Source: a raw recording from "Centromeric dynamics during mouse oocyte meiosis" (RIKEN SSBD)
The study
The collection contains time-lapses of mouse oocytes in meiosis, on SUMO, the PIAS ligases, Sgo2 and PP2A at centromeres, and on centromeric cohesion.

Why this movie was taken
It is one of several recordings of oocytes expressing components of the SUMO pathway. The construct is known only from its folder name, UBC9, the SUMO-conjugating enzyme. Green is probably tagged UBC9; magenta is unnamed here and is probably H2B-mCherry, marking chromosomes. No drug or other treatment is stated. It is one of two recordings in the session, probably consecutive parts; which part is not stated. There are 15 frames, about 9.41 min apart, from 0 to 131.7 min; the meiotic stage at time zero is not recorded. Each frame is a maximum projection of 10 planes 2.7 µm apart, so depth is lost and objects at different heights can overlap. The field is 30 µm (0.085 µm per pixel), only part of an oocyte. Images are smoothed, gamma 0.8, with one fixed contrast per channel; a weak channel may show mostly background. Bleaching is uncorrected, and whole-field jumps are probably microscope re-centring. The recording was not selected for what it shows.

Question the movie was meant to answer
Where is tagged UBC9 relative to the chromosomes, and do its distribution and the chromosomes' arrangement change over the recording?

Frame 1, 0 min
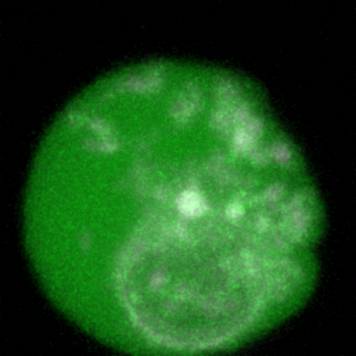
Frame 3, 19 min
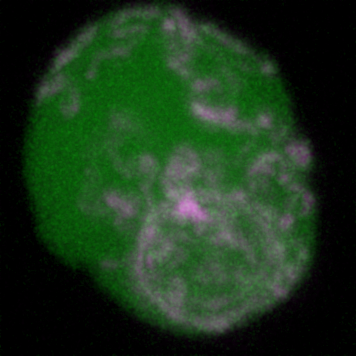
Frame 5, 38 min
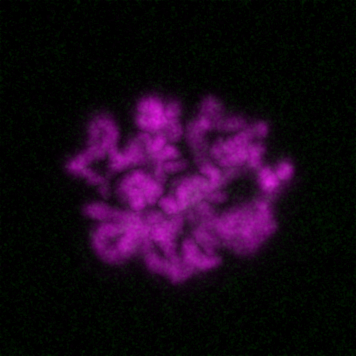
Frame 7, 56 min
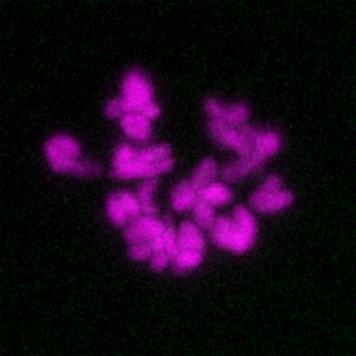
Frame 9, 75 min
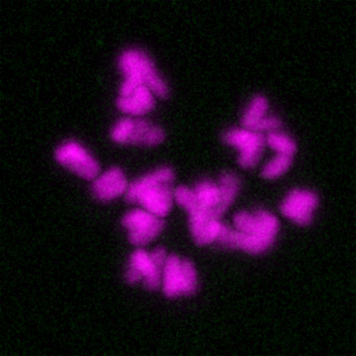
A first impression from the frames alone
Tagged UBC9 leaves the compact chromatin body before the nuclear envelope opens, and faster than the free pool falls. At 0 and 9 min the body is the strongest site of UBC9. By 19 min it stands out mainly by its histone signal. My notes put the loss of UBC9 excess at two thirds or more, against about 40% for the nucleoplasm, with histone signal nearly kept. If the body simply equilibrated with a falling free pool at constant affinity, both should fall by a similar fraction. The larger loss suggests that binding sites, SUMO targets or affinity change during early condensation. Two other UBC9 oocytes of the session also lose nuclear signal in the last frame before breakdown. That the body is pericentromeric heterochromatin, and that CDK1 is the trigger, are guesses.

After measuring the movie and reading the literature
SUMO enzyme leaves oocyte chromatin before nucleus opens
In two of three mouse egg cells examined, UBC9, the enzyme that attaches SUMO, comes off chromatin more than its free pool falls in the last image before the nucleus breaks down, and the third had already leaked by then.

A mouse oocyte keeps its chromatin in a large nucleus, the germinal vesicle, until meiosis resumes. Here tagged UBC9 is nuclear and brightest on a compact histone-rich body at 0 and 9 min; at 19 min, with the nucleus still bounded, the body stands out mainly by histone.

The tests that would settle the mechanism cannot be run: no inert or non-conjugatable control is filmed through breakdown, and UBC9 and SUMO2 are never in one oocyte.

What is seen holds up. From 9 to 19 min the nucleoplasm falls 40%, but UBC9 excess per histone falls 67% over all chromatin and about 70% at the body. Histone-matched unsaturated pixels agree, as does local background removal (-73%). No black point tried makes the losses equal. The body is not special: chromatin in general loses UBC9, and the body is its densest part.

The envelope is mostly sealed at 19 min, with perhaps a slight leak. Oocyte L27 repeats the result (-57% against -26%). L29 does not: its pool falls 73% and its chromatin slope 44%, but its cytoplasm had already reached post-breakdown level. So the claim stands in 2 of 3 UBC9 oocytes, or 2 of 2 still sealed.

In both SUMO2gg oocytes the chromatin slope falls (57%, 38%) while the free pool rises (41%, 22%) in a sealed nucleus, which leakage or bleaching cannot give. This rise is not purely from chromatin: a bright nucleolar sphere vanishes in L20 and foci shrink in L22 in the same frame, and the L22 pool was already creeping up. UBC9 foci also shrink, so loss is not limited to chromatin.

Could the projection produce it? It mixes depths and leaves absolute pool levels uncertain, but histone from the same planes stays, so it is an unlikely source of the difference between the two losses.

The best reading is that chromatin loses UBC9 binding sites or affinity shortly before breakdown. That UBC9 follows SUMO conjugates, that the body is pericentromeric, and that CDK1 or a protease triggers it are all untested. Cooperative binding to a falling pool remains open for UBC9 alone.

The nearest paper I opened, PMC9194678, places SUMO on oocyte heterochromatin in fixed cells. What is left as new is live timing before breakdown relative to the free pool. The probable source, Ding et al. 2018, was not readable, so prior reporting there is not excluded.

The decisive experiment is UBC9 and SUMO2 in two colours, single planes each minute, with an inert nuclear protein to time the leak and a SUMO-E1 or SENP perturbation.

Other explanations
1. Constant-affinity equilibrium with a leaking pool: about 12%. For: UBC9 pool falls 26-40%; L29 fits it if the hidden offset is about 20 or more; DT40 cells lose barrier function in early prophase (PMC8823707). Against: slope/pool about halves in main and L27 at every offset tried.

2. Cooperative or multivalent binding that falls more steeply than the pool, affinity unchanged: about 12%. For: not excluded by the UBC9 data. Against: in SUMO2 the pool rises while chromatin signal falls, though that is another protein and partly fed by the nucleolar sphere.

3. Compaction raising histone per pixel: under 5% as sole cause. Against: body histone 76.0 to 69.6 while its green falls from clipped to 43.1; histone-matched bins all fall.

4. Projection, clipping, gamma, focus, bleaching, bleed-through: about 3%. A maximum projection mixes planes and could miss the body's centre at 2.7 µm spacing, but histone in the same planes does not fall. Clipping works against the effect; bleed-through is small in the UBC9 movies (about 1 unit; up to 3.4 in SUMO2gg). Bleaching cannot raise the SUMO2 pool. Whole-field or plane changes cannot be excluded for the absolute pool levels.

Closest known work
Nearest: PMC9194678 (opened). Fixed mouse oocytes: SUMO at pericentromeric heterochromatin in growing and NSN oocytes and along the heterochromatin rim in SN oocytes; it leaves on prolonged proteasome inhibition; UBC9 collects in SC35 speckles on transcriptional repression (credited there to Ihara 2008). Same: SUMO on oocyte heterochromatin; green-only foci here may be such speckles. Left as new: live timing of UBC9 and SUMO2 loss from chromatin before breakdown, relative to the free pool.

PMC8823707 (opened): chicken DT40 mitosis; barrier weakens early, most interphase chromatin proteins stay until breakdown. Same: early leak. Differs: mitosis; passages returned for SUMO/UBE2I held no SUMO result.

PMC4616058 (opened): SENP3 knockdown in mouse oocytes impairs breakdown; a possible deconjugase; no UBC9 dynamics in the passages read.

PMC3317942 (abstract only): CDK1 phosphorylates UBC9 and raises its activity in vitro.

Ihara 2008: not opened.

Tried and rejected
- Body special versus chromatin in general: rejected; all histone-matched bins fall.
- L29 as a replicate of 'faster than the pool': rejected; the pool falls more and the cytoplasm is already at post-breakdown level.
- Reader's note that two other UBC9 oocytes lose nuclear signal: true (-73%, -26%), but only L27 is still sealed.
- SUMO3ga as non-conjugatable control: starts after breakdown.
- SUMO2 rise as transfer from chromatin only: withdrawn; nucleolar sphere and green-only foci shrink in the same frame.
- Pool change as an artefact of how histone-poor pixels are chosen: rejected; four cut-offs agree.
- Green-only foci in UBC9 also shrink (L27 603 to 56 pixels, L29 1520 to 151), but cannot be tracked one by one, so UBC9 loss is not limited to chromatin.
- Whole-nucleus totals: not used, as these are maximum projections.

